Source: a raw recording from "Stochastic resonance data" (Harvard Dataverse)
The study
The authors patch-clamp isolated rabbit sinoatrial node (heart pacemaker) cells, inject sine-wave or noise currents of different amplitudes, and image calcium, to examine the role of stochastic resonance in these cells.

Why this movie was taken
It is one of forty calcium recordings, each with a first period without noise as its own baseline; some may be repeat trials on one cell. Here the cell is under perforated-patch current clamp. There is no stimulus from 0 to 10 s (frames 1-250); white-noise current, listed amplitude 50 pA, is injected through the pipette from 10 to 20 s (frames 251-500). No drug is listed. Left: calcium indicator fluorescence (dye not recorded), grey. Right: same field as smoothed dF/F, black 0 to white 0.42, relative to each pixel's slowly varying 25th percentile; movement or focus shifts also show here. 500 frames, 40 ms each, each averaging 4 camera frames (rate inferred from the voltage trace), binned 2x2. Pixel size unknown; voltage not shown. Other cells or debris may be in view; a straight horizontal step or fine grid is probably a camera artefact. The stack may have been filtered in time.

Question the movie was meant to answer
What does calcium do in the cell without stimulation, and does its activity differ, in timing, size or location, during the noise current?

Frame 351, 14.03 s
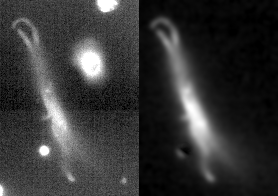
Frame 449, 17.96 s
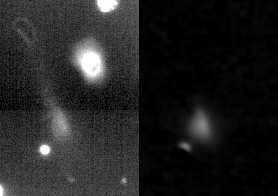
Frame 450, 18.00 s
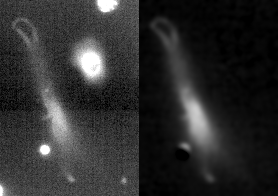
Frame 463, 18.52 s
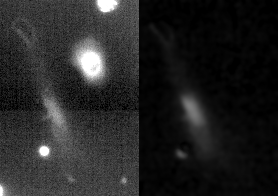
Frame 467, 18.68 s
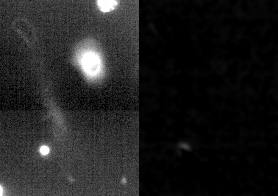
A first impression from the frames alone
A small failed release leaves the middle less ready than a full beat does. Seen: after the failed releases at 12.34 and 18.36 s, the next beats start 0.53 and 0.64 s later, yet are about a third dimmer in the middle, while the arms are nearly normal. In the kymograph the following beat near 13.3 s also looks submaximal in the middle. This is odd because at baseline the same region usually regains full brightness about 0.5 s after a larger whole-cell transient. A single reload time after a single release therefore does not explain it. Inference: the middle released twice within 0.4 s. The second time it lost calcium through the exchanger without the L-type influx of an action potential, so its net store content fell. A failed release may cost the pacemaker calcium that a full beat would repay. Incomplete ryanodine-receptor recovery, or an early local start in those dim beats, could contribute.

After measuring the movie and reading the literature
Dim, staggered beats follow two failed calcium releases
In one heart pacemaker cell, both beats that followed failed local calcium releases were about 25 to 35% dimmer at their peak in the middle, but they were also drawn out in time and their summed signal was not clearly reduced, so a loss of stored calcium is not shown.

What cannot be tested comes first. The claim that a failed release costs the cell calcium needs voltage, a store signal or caffeine, and more failures. None was available: there are two failures, in one cell. The one replicate that could be examined, recording 606, came out against it, though its releases are smaller and differently timed.

What is seen: this rabbit pacemaker cell fires about twice a second. Twice during noise, and never in the 10 s before, its thick middle releases calcium about 0.4 s after a beat without the arms. Both next beats (2 of 2) have middle peaks of 0.67 and 0.76 of noise-period normal, with arms at 0.95 and 0.93 (p 0.0017 for the middle among all full beats). The first reader's observation stands.

The two beats also have an unusual shape. The lower middle begins early, reaches about the height of a failed release and stays there for 5 and 4 frames; none of 33 other full beats exceeds 3. Summed over time, middle signal is 0.91 and 0.92 of noise-period normal, not clearly reduced (p 0.15; lower middle p 0.088; against all beats p 0.059 and 0.025). A low peak is therefore weak evidence for a low store.

Early local starts go with low lower-middle peaks throughout the recording (r -0.70 with time removed). The favoured reading is that the middle partly discharges before the action potential. Against it, two baseline beats, f215 and f228, had leads as long as that of f479 without comparable dimness, and adjusted peaks stay two to three and a half standard errors low. Less store calcium and slow channel recovery both remain possible. A near-matched pair favours one of them: f290 after an early full beat reached 75.9, f326 after an early failed release only 44.3, at the same 0.53 s. But f290 was less staggered.

Could the processing produce this? Each 40 ms frame averages four camera frames, and the depositors may have filtered in time. That blurs leads, which are only one to three frames, and lowers sharp peaks more than flat ones, so it would shrink rather than create the difference. Wide-field imaging sums through depth and cannot say whether fewer sites released or each released less. The dF/F baseline was avoided by using the left panel; saturation clips some bright beats, also shrinking the difference. No repeated frames were found.

The nearest paper opened, PMC8063038, shows failed ignitions. New here is only the shape and size of two following beats. The deposited voltage traces and remaining recordings are the next test.

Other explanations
1) First reader: net store loss because the failed release lacked L-type influx. About 20%. For: adjusted peaks still low; one matched pair, 1 of 1: early full beat f277 (0.42 s) followed by f290 at 0.53 s with middle 75.9, early failed release f311 (0.38 s) followed by f326 at 0.53 s with 44.3. Against: summed signal not clearly reduced; 606 shows no such dimming; f290 also had a much shorter lead than f326 (42 v 78 ms), so the pair is not matched for staggering. Test needed, not possible here: store imaging or caffeine, with voltage.
2) Incomplete ryanodine-receptor recovery after two releases within about 0.4 s. About 20%; predicts the same as 1 in cytosolic dye.
3) Noise current distorting those action potentials. About 8%; failures occur only under noise (2 in 10 s, 0 in the 10 s before), arm and low-end peaks fall 5-10%, so a slightly abnormal action potential is not excluded. Voltage is deposited but not available here.
4) Movement, focus, saturation, splicing. Under 2%.
5) Time since last local release alone: does not account for the two peaks in 598.

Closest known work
Nearest opened: PMC8063038 (passages): missed ignitions preceded by failed escalation of local releases in guinea-pig node cells, Fig 4C. Same: a local release that fails to start a beat. Different: dormant cells under cAMP, and the passages do not measure the next beat region by region. What is left as new: only that in one rabbit cell, 2 of 2 beats after such failures were locally dim and staggered.
Other opened: PMC3695077 (passages): local releases merge into the beat, refilling depends on calcium influx; timing, not size after failure. PMC9855423 (passages): in atrial cells extra late release enhances refractoriness and shrinks the next transient; same logic, other cell and trigger. PMC5612473 (passages): local release properties; nothing on this. PMC13174630 (source).
Not opened, search openings only: PMC8409902, PMC5796647, PMC9730041, PMC11592670.

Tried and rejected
Lead as a full explanation: rejected, peaks remain low after adjustment and f215, f228 are counterexamples. Local level just before the far end rises as predictor: R2 0.12. Interval alone: r 0.34. Movement: wide bands give the same result. Longer area windows: contaminated by the next beat. Dropping f336, itself after a dim beat: no material change. 606 pixel comparison: no consistent dimming. Earlier wording that a 10% real deficit probably remains is withdrawn: the summed-signal deficit is not reliably different from zero.

